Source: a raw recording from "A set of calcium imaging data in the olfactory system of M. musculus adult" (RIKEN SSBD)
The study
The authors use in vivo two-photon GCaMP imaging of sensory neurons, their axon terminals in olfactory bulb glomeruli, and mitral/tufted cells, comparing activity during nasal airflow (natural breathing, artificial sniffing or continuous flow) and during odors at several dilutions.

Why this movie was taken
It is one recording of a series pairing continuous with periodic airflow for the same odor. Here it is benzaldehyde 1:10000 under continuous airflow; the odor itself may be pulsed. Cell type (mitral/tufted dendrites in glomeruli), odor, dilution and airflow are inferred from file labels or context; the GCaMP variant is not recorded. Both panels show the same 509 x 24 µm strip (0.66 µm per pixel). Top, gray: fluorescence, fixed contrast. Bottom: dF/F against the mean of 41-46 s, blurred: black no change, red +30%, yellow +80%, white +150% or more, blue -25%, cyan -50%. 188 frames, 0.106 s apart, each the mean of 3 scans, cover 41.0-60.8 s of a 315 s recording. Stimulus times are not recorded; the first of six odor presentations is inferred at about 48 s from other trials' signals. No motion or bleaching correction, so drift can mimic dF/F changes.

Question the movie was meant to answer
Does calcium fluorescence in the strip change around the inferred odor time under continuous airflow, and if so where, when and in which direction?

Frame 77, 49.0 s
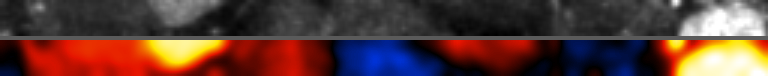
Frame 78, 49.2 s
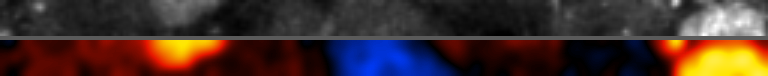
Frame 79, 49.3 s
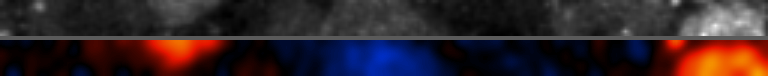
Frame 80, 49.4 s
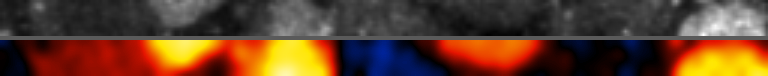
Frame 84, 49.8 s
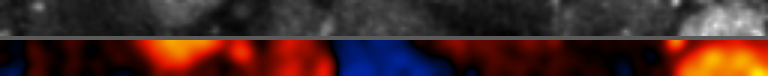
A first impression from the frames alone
One glomerulus is suppressed below rest about 0.4 s after its neighbours are excited, and stays low through the second volley. Seen: the mid-strip glomerulus stays near baseline while its neighbours peak at 48.6-48.8 s, turns clearly low at 49.0 s (about -15 to -17%), remains low at 49.4-49.5 s while both flanking glomeruli are bright, and recovers by about 50.3-50.6 s. It is the longest and deepest dip it shows in this stretch. Inference: lateral inhibition through short-axon or periglomerular cells would fit. A fall needs tonic calcium at rest, so its tufts were probably spontaneously active. The delay may be overstated, because light from bright neighbours could mask an earlier dip. Per my notes, the paired periodic-airflow recording shows a similar dip.

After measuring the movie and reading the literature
One glomerulus dims while its neighbours fire
When the odor is inferred to reach the nose, one glomerulus in the mouse olfactory bulb becomes dimmer than at rest for about a second while glomeruli on both sides light up, and the same glomerulus does so in both recordings examined.

A glomerulus can only be seen to go quiet if it was active beforehand. The one in the middle of this strip appears to have been: before the odor its two ends brighten and dim together (r = 0.93), with swings about two to three times those of the unresponsive region. In the paired movie that contrast is weaker.

When the odor volleys arrive, five other regions brighten and one stays near baseline. The mid glomerulus alone sinks clearly below rest, in 2 of 2 movies. In the main movie it reaches -14% at frame 77 and -17% at frame 78, averages about -7.5% during the second volley and -10% after it, and is back by frame 92. In the paired movie it reaches -16% and is back by frame 87. No window of 5, 10 or 14 frames elsewhere in either trace is as low (0 of 158, 148 and 140). During the second volley of the main movie single frames are not beyond two standard deviations; light from neighbours may be filling the dip, but this was not proved.

The delay does not hold up as a property of the circuit. In the main movie the glomerulus passes two standard deviations five frames after the leader rises; in the paired movie, in the same frame. Indicator decay alone would also slow a prompt silencing.

Could the recording or its processing produce this? Averaging three scans and blurring by 4 um limit timing to about 0.1 s and mix edges with neighbours, which would brighten the glomerulus, not darken it. The excerpt holds one of six presentations, so reliability across trials is unknown. Lateral motion is at most 0.2 pixel. A focus change is not excluded: texture changes more than dimming alone explains, and one small punctum dims by about a quarter. That punctum stays dim after the glomerulus has recovered, so it does not follow the dip.

The cause is untested. Inhibition between glomeruli fits, but so does less sensory input: a dual-colour study found that mitral/tufted suppression nearly always came with reduced glutamate. In the paired movie the resting activity is only weakly tied to airflow (12-14% of power against 74-89% in the other regions), which makes a lost airflow drive unlikely.

The phenomenon is known: suppressed mitral/tufted glomeruli among excited ones, benzaldehyde included, are reported in PMC11908152. The likely source paper could not be opened. What remains is a lead: a similar dip under both airflow labels, in one glomerulus, once each.

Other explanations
1. Reduced sensory or glutamate drive (odor inhibiting spontaneously active sensory neurons, or presynaptic inhibition), about 41%. For: PMC8059884 found MT suppression nearly always with glutamate suppression, 21% and 17% of pairs in awake mice. Against: nothing here; axons not imaged.
2. Focus or depth change at odor time, about 9%. For: texture correlation of the averaged dip image with baseline is 0.94 against 0.98-0.99 for equally dim spontaneous frames; a small punctum in the unresponsive region (x 625) is 22-28% dimmer from frame 73 in the main movie and -24% in frames 80-86 of the paired one; there another punctum (x 38) rises 49% in frames 80-86. Against: the x 625 punctum stays about 20-33% low in frames 92-120, when the glomerulus has recovered; the punctum at x 38 is steady in the main movie (within 4%); no lateral shift; the surrounding unresponsive region does not stay dark. Scattered light also lowers texture correlation and complicates puncta.
3. Airflow change at valve switching, under 5%. Against: in the paired movie only 12-14% of the mid glomerulus's fluctuation power is near the airflow rate, against 74-89% elsewhere, and those locked regions are mostly excited. For: the main core's largest spectral peak is at 1.72 Hz with 17-19% of power, so some locking is not excluded.
4. Blood volume, under 3%: too fast and confined.
5. Spontaneous pause, under 2% with 2 of 2.
6. Colour-scale artefact, under 1%: also in gray panel.

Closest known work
Nearest opened: PMC11908152, two-photon imaging of mitral/tufted glomeruli in awake mice, benzaldehyde among the odors; 125 of 915 categorised responses purely 'decreasing', beside excited glomeruli in the same field; suppression scales with excitation; explained in a model by interglomerular inhibition. Same: cell type, readout, odor, sign. Differs: no continuous versus periodic airflow comparison; 1.2 s response window.
PMC8059884 (opened): MT suppression nearly always accompanied by less glutamate; main rival.
PMC6597857 (opened): artificial inhalation; suppression in 9% of mitral and 2% of superficial tufted responses; detection depends on baseline activity.
PMC13116878 (opened): glomerulus-specific basal activity, partly airflow-driven.
PMC7335155 (opened): antagonism in sensory neurons.
PMC3610170 (opened): MTC imaging, anesthetized and awake; not specific to this.
PMC6474342 (Economo 2016): not in the open collection.
Left as new: at most that suppression looks similar under both airflow labels in one glomerulus.

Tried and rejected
A 0.4 s delay as a property of the circuit: seen in 1 of 2 movies, absent in the other. Spillover as proof of an earlier masked fall in the main movie: corrected values stay inside noise, and the coefficient is poorly constrained (0.03-0.12). Puncta as focus markers: mixed result, focus change not excluded. Lateral motion, duplicate frames: not supported. Airflow-driven tonic activity: little support. Source paper search failed.

